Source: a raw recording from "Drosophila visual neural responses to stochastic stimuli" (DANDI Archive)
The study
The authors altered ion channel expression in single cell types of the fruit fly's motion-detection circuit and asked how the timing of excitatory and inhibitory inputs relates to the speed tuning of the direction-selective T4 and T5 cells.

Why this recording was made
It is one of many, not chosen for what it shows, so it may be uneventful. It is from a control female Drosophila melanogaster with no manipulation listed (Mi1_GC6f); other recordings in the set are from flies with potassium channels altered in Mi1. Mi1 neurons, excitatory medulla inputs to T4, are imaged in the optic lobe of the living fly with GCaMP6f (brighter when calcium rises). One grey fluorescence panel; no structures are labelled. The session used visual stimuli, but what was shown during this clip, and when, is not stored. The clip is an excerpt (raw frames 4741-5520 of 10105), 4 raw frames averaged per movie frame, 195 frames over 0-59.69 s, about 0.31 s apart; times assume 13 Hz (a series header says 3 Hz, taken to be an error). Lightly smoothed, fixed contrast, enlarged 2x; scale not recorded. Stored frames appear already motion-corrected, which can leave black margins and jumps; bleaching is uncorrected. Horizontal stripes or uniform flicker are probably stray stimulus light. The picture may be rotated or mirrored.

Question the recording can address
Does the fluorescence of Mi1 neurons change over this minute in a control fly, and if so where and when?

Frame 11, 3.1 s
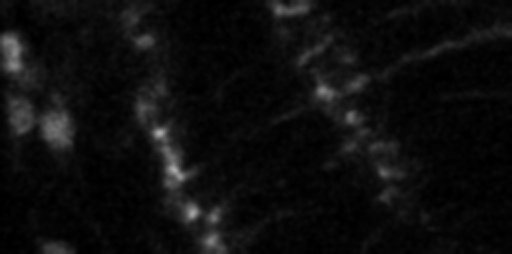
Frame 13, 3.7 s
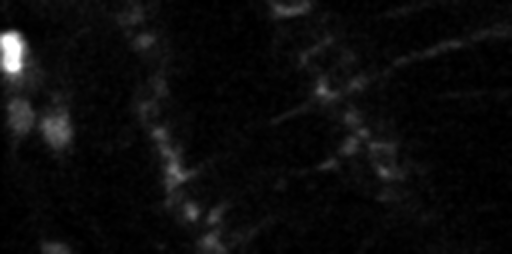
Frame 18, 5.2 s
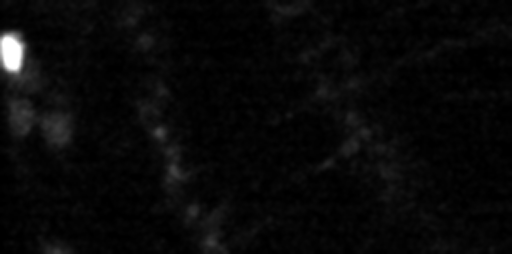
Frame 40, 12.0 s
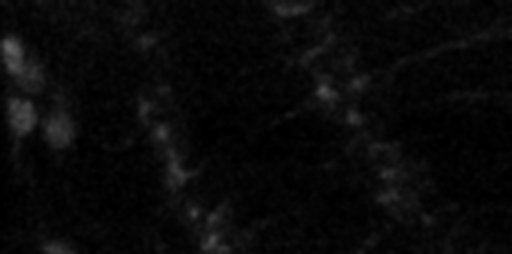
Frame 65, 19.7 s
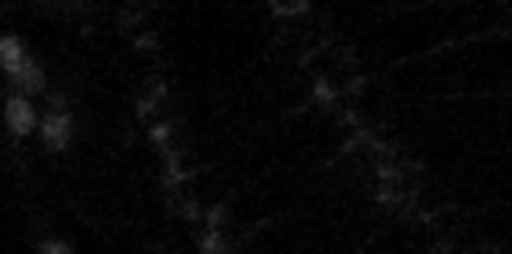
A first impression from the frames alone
One inner-band process brightens late and lingers in the two rises where the edge soma surges, so it may be that cell's neurite. Seen: in the first rise this process and the focus it meets are weak at 2.5 s, become clear by 3.4-3.7 s, and still stand out at 4.9-5.2 s while most of the inner band fades. In the third rise it is inconspicuous at 22.8 s, starts at 23.7 s, and is bright at 24.3 and 25.5 s. These are the only two rises in which the edge soma clips. At similar phases of the other rises (33.8, 44.3 and 54.5 s) the process looks fainter. Inference: it could belong to the edge cell. If so, the surge is a whole-cell event reaching synaptic layers, not a somatic peculiarity, and the cell is more likely a real columnar neuron. Alternative: a neighbouring column with a delayed receptive field, coinciding by chance in only two events.

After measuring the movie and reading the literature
One cell body and distant branch flare together
In one living fly, a cell body at the edge of the view flared strongly in two of five strong activity waves, and of 37 bright spots measured elsewhere only three, all along one thin branch about 330 pixels away, flared selectively in the same two waves, so they are probably parts of one neuron, although no physical link was seen.

Mi1 neurons relay light increments to motion-detecting T4 cells. In this control fly two arbor bands brighten about every 10 s, five times strongly. One soma at the tissue edge surges in two of the five.

What cannot be tested comes first. There is no volume stack, photoactivation or stimulus record, so whether soma and branch are one cell cannot be shown. Soma-to-arbor matching in other flies failed: 0 of 2 testable movies gave a match stable across halves, although one looked discrete over its whole clip.

The reader's observation itself holds. A thin process entering the right-hand band rises late and lingers in the same two waves. Of 37 bright loci, 3 respond more than 1.5 times as strongly in the surge waves, and all lie on this process (ratios 2.1-3.2, median 0.96). A neighbouring column responds strongly in all five.

I ran the reader's proposed check on the available frames. With band means removed, the pixel that best matches the unclipped soma rim lies on the process (r 0.90, search-wide null 0.55). Held-out prediction is firmer: a model trained on the first 15 s, holding one surge, predicts the rest of the soma trace at R2 0.67-0.88 from the three process loci, against at most 0.10 from the other 34. The reverse direction gives 0.89-0.93, next best 0.54. The soma follows the process in 5 of 5 rises, some by less than a frame.

Several results weaken the reading. Outside the surges a neighbour correlates as well as the process. In the second half alone the best pixel is in the tuft, off the process. At 45.8 s unrelated loci also rise. Only 1 of 3 somata here matched a process. The process runs toward the lower outer band, far from the soma, and no neurite joins them.

Could the processing have made this? Four-frame averaging and smoothing blur timing but cannot create selectivity for one structure. Fixed contrast clips the soma, avoided by using its rim. The excerpt, 780 of 10105 raw frames, limits us to two surges. A single plane hides out-of-plane columns, which keeps the shared-stimulus rival alive at about 22%.

I put one-cell identity at 70%. Any spread to layers contacting T4 is untested; this band may be M5 (inference). The source paper could not be opened. Compartment calcium coupling is known generally (PMC6664352); what remains is one probable instance in an Mi1-labelled cell.

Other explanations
1. A different Mi1 cell seeing the same local stimulus, with the soma's own column out of plane; about 22%. For: lateral offset, only two surges, unknown stimulus, (380,147) matches as well outside the surges, second-half peak off the process. Against: 34 other loci in the plane do not predict the soma in either direction, though this cannot exclude an out-of-plane column.
2. General slowness of somata and shafts after regression; about 5%. For: soma 3 maps near (382,146-390,142), r 0.60-0.61, upper axon residual 0.52. Against: 0.67 remains over all frames after regressing out somata 2 and 3; other shafts lack the surge ratio.
3. Artefact of clipping, drift, row bleed or scattered light; under 3%. Against: unclipped rim, different image rows, about 330 px apart, neurite-shaped map.
A non-Mi1 cell labelled by the driver is not excluded; it would still be one cell.

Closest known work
Nearest opened: PMC6664352 (passages), a review of calcium in somata, axons and dendrites. Same: compartments of one neuron carry related but differently shaped calcium signals. Differs: passages read concern mostly spiking mammalian neurons. What is left as new is only a probable instance in one Mi1-labelled cell.
PMC6974354 (abstract only): soma, trunk and tuft coupling in mouse layer 5; identified cells, other animal.
PMC6079023 (opened, passages): calcium indicators in Mi1 layers 8-10; passages read do not compare soma with arbor.
PMC5435463 (opened, passages): Mi1 connectivity and column anatomy; no activity.
PMC13643278 (opened, passages): ion-channel location in T4/T5; no Mi1 soma calcium in the passages read.

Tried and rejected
The other two somata here: broad or unstable maps; soma 2 changes place between halves at about null level, soma 3 moves from (390,142) to (132,2). First rim mask of one pixel, replaced in a check. Deconvolved soma trace: same location, weaker (0.52). Tracing a soma neurite: only a short tail below the soma. Claiming a replicate in rec_15982607: withdrawn after split halves. Treating the 45.8 s event as specific: weakened, as unrelated loci also rise. Claiming pure-correlation specificity outside the surges: rejected.

